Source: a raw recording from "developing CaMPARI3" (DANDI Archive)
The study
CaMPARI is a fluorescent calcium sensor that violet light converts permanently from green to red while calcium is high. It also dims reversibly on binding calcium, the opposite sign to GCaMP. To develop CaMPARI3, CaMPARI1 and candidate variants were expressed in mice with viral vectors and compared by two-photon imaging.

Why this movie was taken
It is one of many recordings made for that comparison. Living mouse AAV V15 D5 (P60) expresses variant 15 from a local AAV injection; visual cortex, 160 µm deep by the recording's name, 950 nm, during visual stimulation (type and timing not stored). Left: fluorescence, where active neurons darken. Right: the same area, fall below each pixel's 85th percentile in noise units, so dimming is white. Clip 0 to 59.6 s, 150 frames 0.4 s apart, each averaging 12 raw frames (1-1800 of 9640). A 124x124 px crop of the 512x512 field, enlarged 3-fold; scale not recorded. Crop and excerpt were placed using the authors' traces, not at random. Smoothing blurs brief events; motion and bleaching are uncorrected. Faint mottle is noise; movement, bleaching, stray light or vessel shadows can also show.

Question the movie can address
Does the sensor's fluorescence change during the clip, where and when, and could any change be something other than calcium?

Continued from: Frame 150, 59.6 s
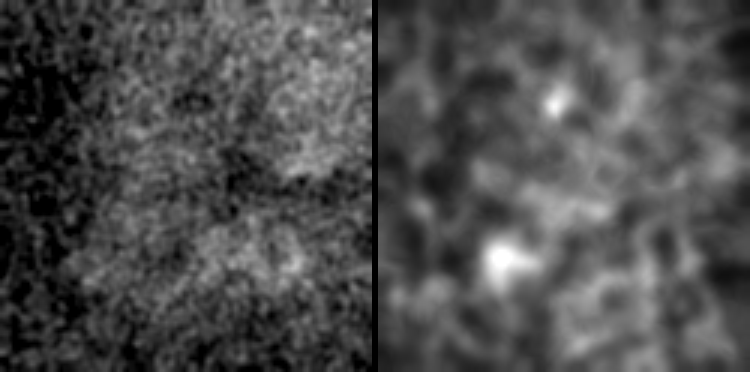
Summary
Neurons in mouse visual cortex carry CaMPARI variant 15. Spikes open voltage-gated calcium channels, calcium-bound sensor dims, and fluorescence should recover as pumps remove calcium. No permanent conversion is expected without violet light.

The labelled cells and neuropil stay bright until about 7.5 s. Shared dimmings of 5 to 12% then fall most steeply near 8.0, 20.4, 32.4, 44.4 and 56.4 s, every 12 s, and the first four recover over several seconds. A brief 4% dip near 40 s and a weak one near 51 s also reverse. The bright level itself sinks by nearly 10%, mostly across the first event, so bleaching or a lasting shift contributes to the slow decline.

One compact body, probably a soma or thick process, responds strongly with the first, fourth and fifth dimmings, falling 11 to 19% more than its surroundings, and at most weakly with the second and third. Its falls peak near 11 s and 46 to 47 s and recover over about 4 s or more; the third persists at 59.6 s. A neighbouring rimmed soma shows no convincing response. Bleaching cannot explain the recoveries, but small tissue movements recur throughout.

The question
The movie answers partly. Fluorescence clearly changes. The compact body gives the best evidence for calcium, with strong local falls from about 8.4, 44.4 and 56.4 s. At 50.0 s it has regained less than half of its extra fall while the neuropil is about three quarters recovered, which a common light change would not explain. The tissue slides slightly sideways during these falls, but that would cost the body only a per cent or two; a change in depth remains a rival.

In the 12 s dimmings, poorly and well labelled tissue lose a similar fraction of their light. That argues against added screen light, but neuropil calcium, blood absorption and focus all remain; only the dip near 40 s was almost equal everywhere. Stimulus times are not stored, so no change can be proved visually evoked. The rhythm makes it likely: a published CaMPARI2 protocol for mouse visual cortex used 4 s of drifting grating and 8 s of blank [PMC6202339], and the longer dimmings here stay low for about 4 s.

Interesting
1. The compact body responds strongly to only three of five dimmings. It may be tuned to certain stimuli, such as grating directions, or fire variably from trial to trial. The pattern is fairly secure, its cause is not. Stimulus logs and the full 9640 frames could show whether one stimulus predicts its responses.

2. The 12 s rhythm keeps the same phase, within about half a second of each recording's start, in a second field of this mouse sampled some 250 s into its own recording. A CaMPARI1 recording from another mouse, where stimuli are not stated, shows a similar rhythm. A clocked stimulus is thus more likely than a free-running vessel rhythm, but evoked blood flow could follow the same clock. I am confident of the recurrence and unsure of the source. Blank-screen trials, a calcium-insensitive fluorophore and motion-corrected traces would separate these.

3. A second compact site in the neuropil shows its first clear fall from 58.8 s, while the body's fall spreads towards the dark oval. Two cells or processes could be joining one response, or a tissue shift could produce both. Confidence is low. The following frames, registered, would show whether both recover, and a depth stack whether they belong to one cell.

